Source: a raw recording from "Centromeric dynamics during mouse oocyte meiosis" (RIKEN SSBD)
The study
Confocal time-lapses of mouse oocytes in meiosis, concerned with SUMO, PIAS ligases, Sgo2 and PP2A at centromeres, and with centromeric cohesion. The set includes oocytes with or without Sgo2 that express CENP-C alone or CENP-C fused to PIAS1 or to a dominant-negative PIAS1.

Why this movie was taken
It shows a Sgo2+/+ oocyte expressing mNeonGreen-CENP-C without PIAS1, probably a control for the PIAS1 fusions (our inference). It is one of two recordings in its session, probably consecutive parts, and is very short. Left panel: fluorescence, a maximum projection of 21 planes 1.2 µm apart; green is mNeonGreen-CENP-C, which targets kinetochores, and magenta is H2B-mCherry (chromosomes). Right panel: transmitted light, middle plane only. Field 30 µm, 0.068 µm per pixel. Three frames, about 1.8 min apart, 0 to 3.599 min; the meiotic stage at the first frame is not recorded. Depth is lost in the projection. Jumps of the whole field are probably microscope re-centring. Images are smoothed, gamma 0.8, with fixed contrast for this movie; bleaching is uncorrected.

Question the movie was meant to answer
Not stated; for this clip, how are the kinetochore signals and chromosomes arranged, and does anything change over these few minutes?

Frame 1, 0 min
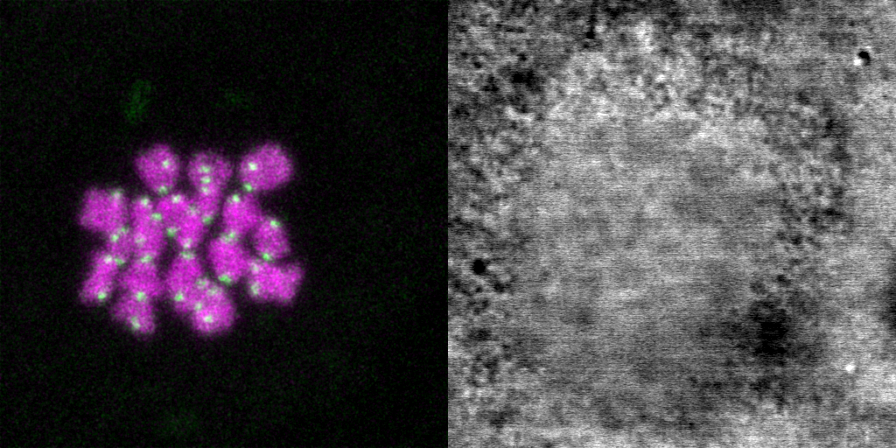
This mouse oocyte is probably in meiosis I, with its chromosomes still joined as homologous pairs (bivalents). A mouse oocyte has 20 bivalents. In each, arm cohesion beyond the crossovers holds the homologues together, while sister kinetochores act as a unit and pull toward the same pole. In mouse oocytes Sgo2 recruits PP2A to centromeres, protecting Rec8 cohesin there when separase cuts arm cohesin at anaphase I (PMC3816256), so sisters stay together until meiosis II. This oocyte has Sgo2 and carries CENP-C without PIAS1, so it probably shows the baseline arrangement.

About 37 CENP-C foci resolve, close to the 40 expected if each pair of sister kinetochores forms one focus. Many compact H2B bodies carry foci at opposite ends; several peripheral ones carry both along their inner side with H2B-rich arms outward, as expected of telocentric mouse bivalents around a spindle. Recognisable pairs lie about 1.4–3 µm apart along a similar axis, whereas meiosis II chromosomes would carry close sister pairs. Overlap prevents an exact count.

The bivalents spread over about 15 by 13 µm and form no narrow plate. Clear pairs in two other oocytes of this session lie 3–5 µm apart, so these bivalents look less stretched; in mouse oocytes stretching follows spindle elongation between prometaphase and metaphase (PMC12457643). Both points suggest prometaphase, although a tilted metaphase plate could look similar. No nuclear envelope is evident, and the chromosomes lie in a granule-poor zone that probably includes the forming spindle, which is unlabelled here.

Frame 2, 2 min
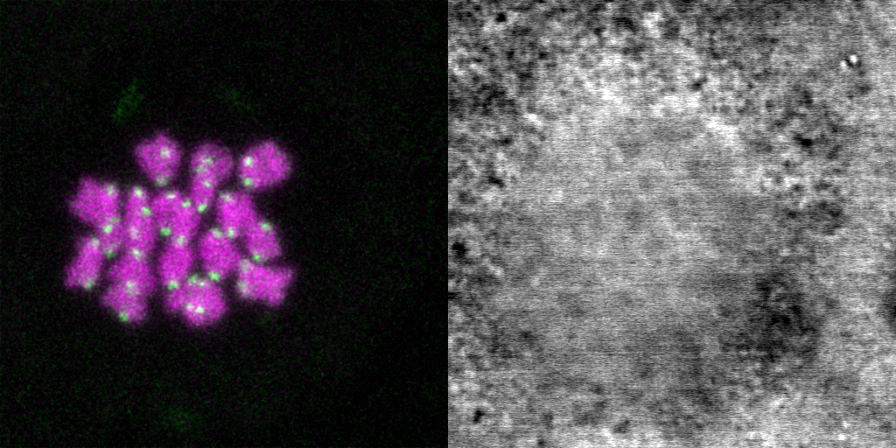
The oocyte is still holding its homologues together: the recognisable CENP-C pairs stay about 1.3–3 µm apart and no bivalent divides, so nothing suggests anaphase I. Linkages that persist while kinetochores probably pull against them fit intact arm cohesion, but this clip does not test Sgo2's centromeric protection.

Beyond a shared drift, the bivalents turn together by roughly 3–4°, and the granule-poor zone around them turns by about the same angle. The probable spindle therefore seems to swing as one body with its chromosomes, though rotation of a larger part of the oocyte is possible. Once this turn is allowed for, most kinetochores move only about 0.2 µm, so neighbours stay neighbours.

Smaller local adjustments ride on the turn. Near the middle, two end-to-end bivalents shift sideways past each other by roughly 0.5 µm, so kinetochores that partly overlapped now resolve as foci about 0.9 µm apart. Beside them, the facing kinetochores of another end-to-end pair, about 0.85 µm apart before, close up into one signal. Changing microtubule pulls or pushes probably drive this, though rotation in depth could contribute. Spacing changes of a few tenths of a micron are too small to call stretching.

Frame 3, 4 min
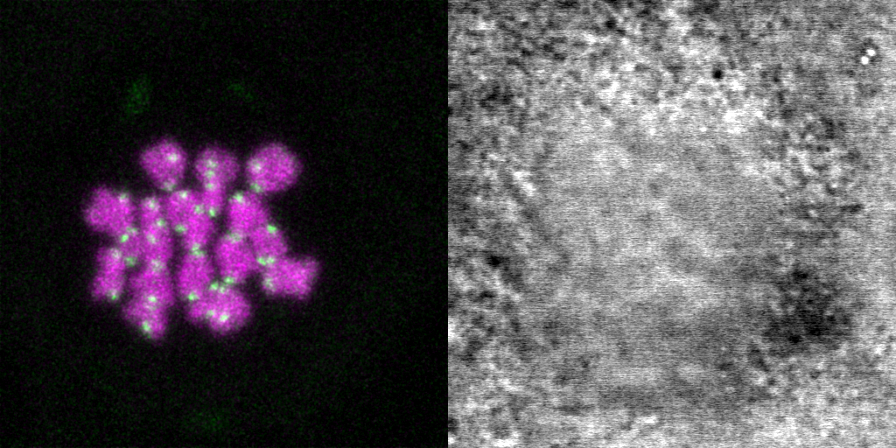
The oocyte keeps its homologues linked while the bivalents swing back together within the probable spindle. They turn by roughly 5° in the opposite direction to the earlier turn, leaving a net turn of only about 2° from the start. Apart from the shared drift, bivalents at one end of the common kinetochore axis shift about 1 µm sideways relative to those at the other, and the flanks move oppositely along it. The group is therefore rocking rather than turning steadily. The granule-poor zone near the chromosomes turns with them, while granules farther out match too poorly to show whether the whole oocyte turned.

Faint patches of mNeonGreen signal beyond both ends of that axis turn by a similar angle. They are probably spindle-pole material: in another oocyte of this session similar patches flank the bivalents for hours and are lost as anaphase I begins.

Individual bivalents also adjust. One at the flank slides just over 1 µm outward past its neighbour, bringing one CENP-C focus from each to about 0.65 µm apart. The two middle bivalents slip back, their facing kinetochores returning from about 0.9 to 0.5 µm apart, so their earlier slide was transient. Changing microtubule forces probably drive both. Recognisable homologue pairs keep their spacing, so no bivalent visibly stretches or separates.

Over this short clip the chromosomes neither tighten into a narrow plate nor enter anaphase, consistent with prometaphase or early metaphase I.

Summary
This Sgo2+/+ mouse oocyte is probably in prometaphase or early metaphase I. Chiasmata and arm cohesion hold homologues together as bivalents, while spindle microtubules probably act on their kinetochores. At 0 min, about 37 CENP-C foci resolve, near the 40 expected of 20 bivalents, and recognisable pairs lie about 1.4–3 µm apart along a roughly shared axis. The bivalents spread over about 15 by 13 µm and form no narrow plate, although a tilted plate could look similar in projection. By 2 min the whole group has turned by roughly 3–4°, and two end-to-end bivalents near the middle have shifted past each other by about 0.5 µm. By 4 min the group has swung back by roughly 5°, the middle bivalents have slipped back, and one flank bivalent has slid just over 1 µm outward past its neighbour. Changing microtubule forces probably drive the individual slides; the rocking could come from the spindle or the whole oocyte. Throughout, recognisable homologue pairs stay about 1.3–3 µm apart and none divides, so linkage persists.

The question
The movie answers this partly. All three frames show CENP-C as discrete foci on compact bivalents: many carry foci at opposite ends along a common axis, while several peripheral ones carry both foci on their inner side with arms outward. Comparing 0 with 2 min, and 2 with 4 min, shows a small collective turn that reverses and local slides of about 0.5–1 µm, but no congression into a plate, clear stretching or anaphase. Another oocyte of the session, followed for longer, separates its homologues about 5.3 h into its long recording, which supports meiosis I here. Projection overlap prevents pairing every kinetochore or counting all 20 bivalents. Without a spindle marker, attachment is inferred. The clip cannot test Sgo2's protection of centromeric cohesin, which matters from anaphase I, or the effect of PIAS1.

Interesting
1. Faint mNeonGreen patches lie beyond both ends of the kinetochore axis, about 22 µm apart, in every frame. They could be CENP-C fusion protein at spindle poles, or autofluorescence. Another oocyte of the session shows similar patches that flank its bivalents for hours and are lost as anaphase I begins, so confidence that they mark poles is moderate; why they carry signal is unknown. Pericentrin and tubulin labelling, with an uninjected control, would test it.

2. Peripheral bivalents point their arms outward and their kinetochores inward. Spindle microtubules or chromokinesins might push arms out while kinetochores stay engaged with the spindle. The arrangement is fairly clear, but its cause is uncertain. Three-dimensional tracking with labelled microtubules, with and without inhibition of the chromokinesin Kid, would test it.

3. Bivalents rock together by a few degrees, first one way and then back, yet some neighbours slide independently. The spindle may couple them mechanically while individual attachments still adjust. Other oocytes of the session turn by about 1° to 6° between frames, so this is not unusual. Confidence is good for the motion and low for the mechanism, because three projected frames cannot exclude rotation in depth. Faster three-dimensional imaging with labelled poles and cortex would separate spindle rotation from oocyte rotation, and cold-stable fibre staining would show attachments.

